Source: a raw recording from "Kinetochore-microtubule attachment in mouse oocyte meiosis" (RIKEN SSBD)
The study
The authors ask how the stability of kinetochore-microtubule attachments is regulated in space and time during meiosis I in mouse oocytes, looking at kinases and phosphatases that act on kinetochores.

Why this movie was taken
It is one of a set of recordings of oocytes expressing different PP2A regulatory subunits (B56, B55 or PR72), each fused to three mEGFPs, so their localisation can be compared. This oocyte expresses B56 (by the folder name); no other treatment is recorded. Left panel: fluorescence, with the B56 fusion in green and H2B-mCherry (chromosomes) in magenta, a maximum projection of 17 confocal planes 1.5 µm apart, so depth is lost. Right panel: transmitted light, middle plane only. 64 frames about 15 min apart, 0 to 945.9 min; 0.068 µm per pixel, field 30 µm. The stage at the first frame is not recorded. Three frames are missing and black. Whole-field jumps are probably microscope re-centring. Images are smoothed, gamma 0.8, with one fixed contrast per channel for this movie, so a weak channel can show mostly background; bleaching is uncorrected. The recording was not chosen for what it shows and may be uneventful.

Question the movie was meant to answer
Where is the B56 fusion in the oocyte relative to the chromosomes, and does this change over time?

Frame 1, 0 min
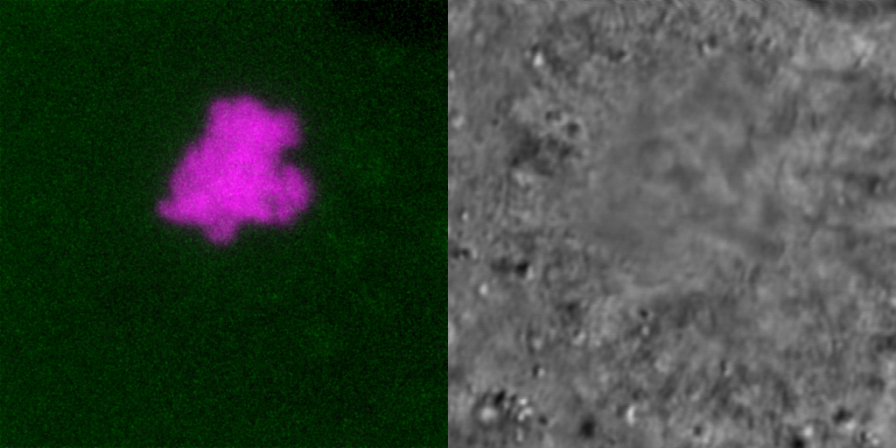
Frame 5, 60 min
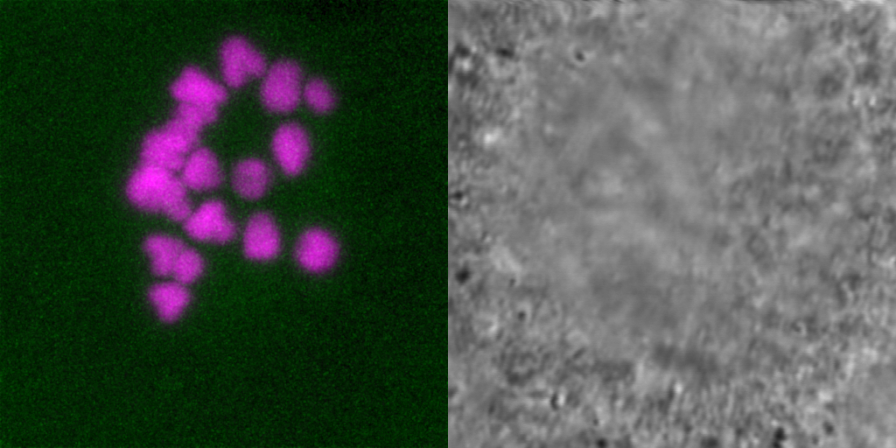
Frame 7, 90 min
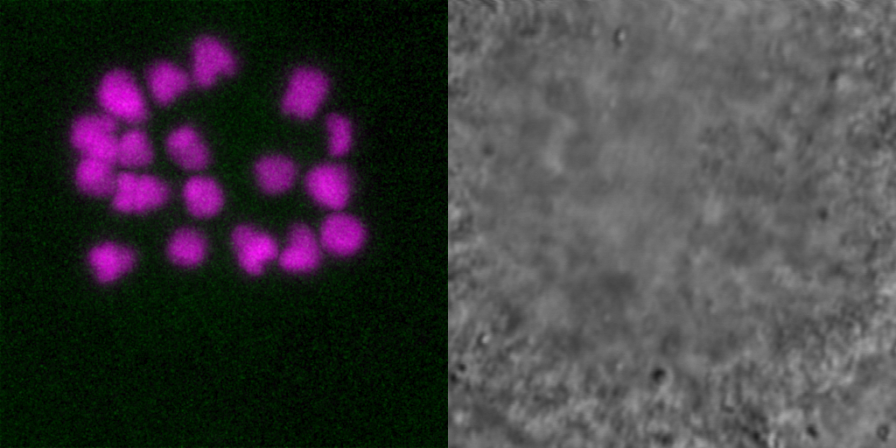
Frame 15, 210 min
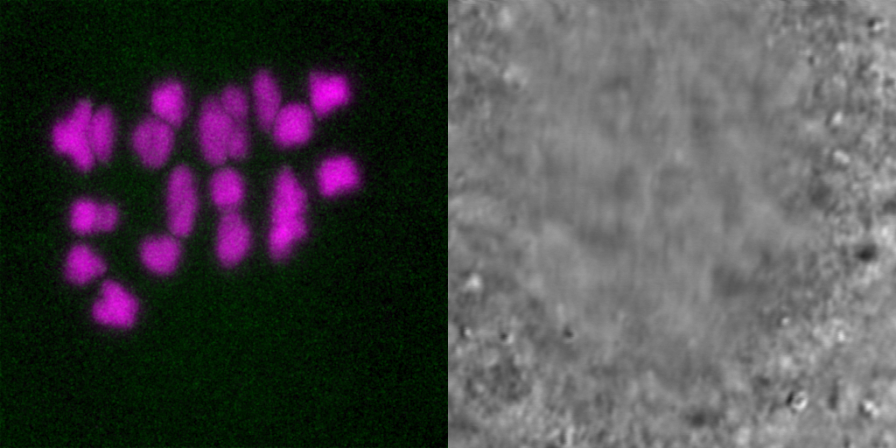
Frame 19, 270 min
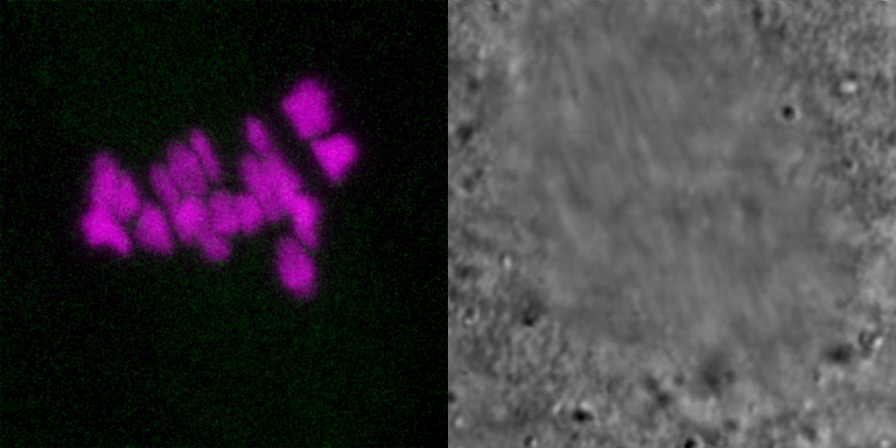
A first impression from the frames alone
B56 reaches chromosomes late in both divisions, and misaligned chromosomes carry it too, as a timer would predict. Seen: no B56 points appear on bivalents through 180 min. Faint points emerge as bivalents stretch (about 240–270 min) and are clearest at 285–330 min. In meiosis II, B56 is undetected on the egg's condensed dyads for hours, then rises from about 676 min, and off-plate bodies carry it as the band does. Established: in mitotic cells, kinetochore B56 is generally high before attachment and falls as attachments mature. Inference: the late rise in both rounds, without dependence on alignment in meiosis II, suggests a cell-cycle clock (for example rising CDK1 activity) more than local tension. Detection limits and optical drift could mimic a rise.

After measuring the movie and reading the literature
B56 phosphatase loads gradually onto egg chromosomes, twice
In 4 of 4 mouse egg recordings, the phosphatase subunit B56 rises on chromosomes late in the first division and rises higher in the second, and in the one egg tested chromosomes outside the main plate carry it too; the source paper's abstract already reports the first-division rise.

What cannot be tested comes first: these movies have no CDK1 or tension manipulation, no kinetochore marker and only projected images. They can show when B56 is on chromosomes, not why.

The observation itself holds. In 4 of 4 B56 oocytes, chromosome-associated B56 is near zero early in meiosis I, higher late in meiosis I, and higher still late in meiosis II, relative to H2B. One B55 and one PR72 oocyte show neither rise above zero. In L12 sparse spots appear from about 240 min, and signal in meiosis II is present from about 661 min. Bodies outside the plate carry it: 39 of 40 object-frames exceed the empty-cytoplasm limit. These are a few bodies in one oocyte, and they reach about 70% of the band, so 'as the band does' is too strong.

Artefacts account for part only. Some of the 826 min step is optical. Bleed-through fails because the brightest H2B has no green. Projection matters more for geometry: it merges bivalents, hides depth and may hide stretching in L22. Smoothing and fixed contrast make weak spots vanish, so onset times depend on brightness.

L22, by far the brightest, shows this. Spots emerge at 135-180 min on scattered chromosomes of unchanged projected length, grow until anaphase, vanish and return by about 555 min. Coincidence with stretching in L12 is thus partly a detection limit. This rests on one oocyte. Loss after anaphase I is seen in L12, L11 and L22 but is unclear in L13.

Loading that follows cell-cycle stage is the best-supported reading. Against it, the band is brighter than off-plate bodies, and one of fifteen L22 frames shows a link between spot brightness and position. The clock's identity, and whether BubR1 or shugoshin is the receptor in meiosis II, are inferences.

The core is already published. The source abstract reports progressive B56 recruitment in meiosis I from a Cdk1 timer, independent of stretching; the nearest opened paper, PMC7072534, repeats it and cautions that the kinase is unproven in oocytes. PMC12436617 reports PP2A rising in prometaphase I and Sgo2 returning by metaphase II, making a second B56 rise expected. The source paper's full text was unavailable. A lead, that egg chromosomes reload B56 ahead of polar-body chromosomes, is clear in L12 but mixed in L22 and L13.

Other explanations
1. Tension or stretching recruits B56: weakened, not excluded. Against: L22 onset with flat projected length, L12 off-plate dyads positive. For: L12 spots do coincide with congression, and band exceeds off-plate late on. About 20%.
2. Focus, depth or brightness drift makes the whole rise: unlikely. The ratio to H2B rises in 4 of 4 B56 movies and in neither control, and polar-body-side chromosomes in L12 stay at zero in the same frames with similar H2B. It does explain part of the 826 min step. About 5% as main cause.
3. mCherry bleed-through: frame 1 of L12 has the brightest H2B and zero green excess, and controls are not positive on average. About 1%.
4. Slow accumulation of the expressed fusion: total expression was not measured. L12 ring background falls from about 23 to 9 during meiosis I, against this; L22 background rises late, so it may contribute in meiosis II. About 10%.
5. A different receptor in meiosis II (Sgo2/centromere or arm-wide, not BubR1): untested; late L22 signal looks chromosome-wide. About 50%; changes the receptor, not the timing.

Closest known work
Nearest opened: PMC7072534 (review, passages read): restates B56 and phospho-BubR1 accumulation in metaphase I independently of tension, and warns that Cdk1/Plk1 has not been shown to set the timer in oocytes.
Source, Yoshida et al. 2015 (no PMC id found; only abstract read): same late, stretch-independent loading in meiosis I; abstract silent on meiosis II.
PMC12436617 (passages read): endogenous Sgo2 and PP2A at centromeres rise from early to late prometaphase I; cites Sgo2 displaced at meiosis I exit and recruited again at high levels into metaphase II. Fixed spreads, and Sgo2 rather than live B56 for the second round.
PMC7363986 (passages read): restates CDK1-BubR1-PP2A stabilisation at 4-6 h after GVBD.
PMC8013787 (passages read): tension and Sgol2-PP2A at metaphase II; no live B56 time course in the passages read.
PMC8967304 (passages read): PP2A in metaphase II oocytes at fixed times.
PMC6680117 (searched passages): no B56 found beyond references.
LEFT: a live second rise of B56 in meiosis II (4 of 4) and labelled off-plate dyads (1 oocyte), not found in what I could open; expected from the known work.

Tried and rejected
Bleed-through and pure refocusing as main causes. Whole-mask excess in L12 frames 26-45 was not used for onset because egg and polar-body chromosomes and a bright green body mix. Bivalent length in L12 cannot be followed through alignment because objects merge. The L11 trace between about 430 and 630 min was rejected because its mask touches the bright green body. L22's brightness-versus-distance test is weak because of viewing angle. 'Polar-body chromosomes carry no B56' was dropped after L22 and L13.

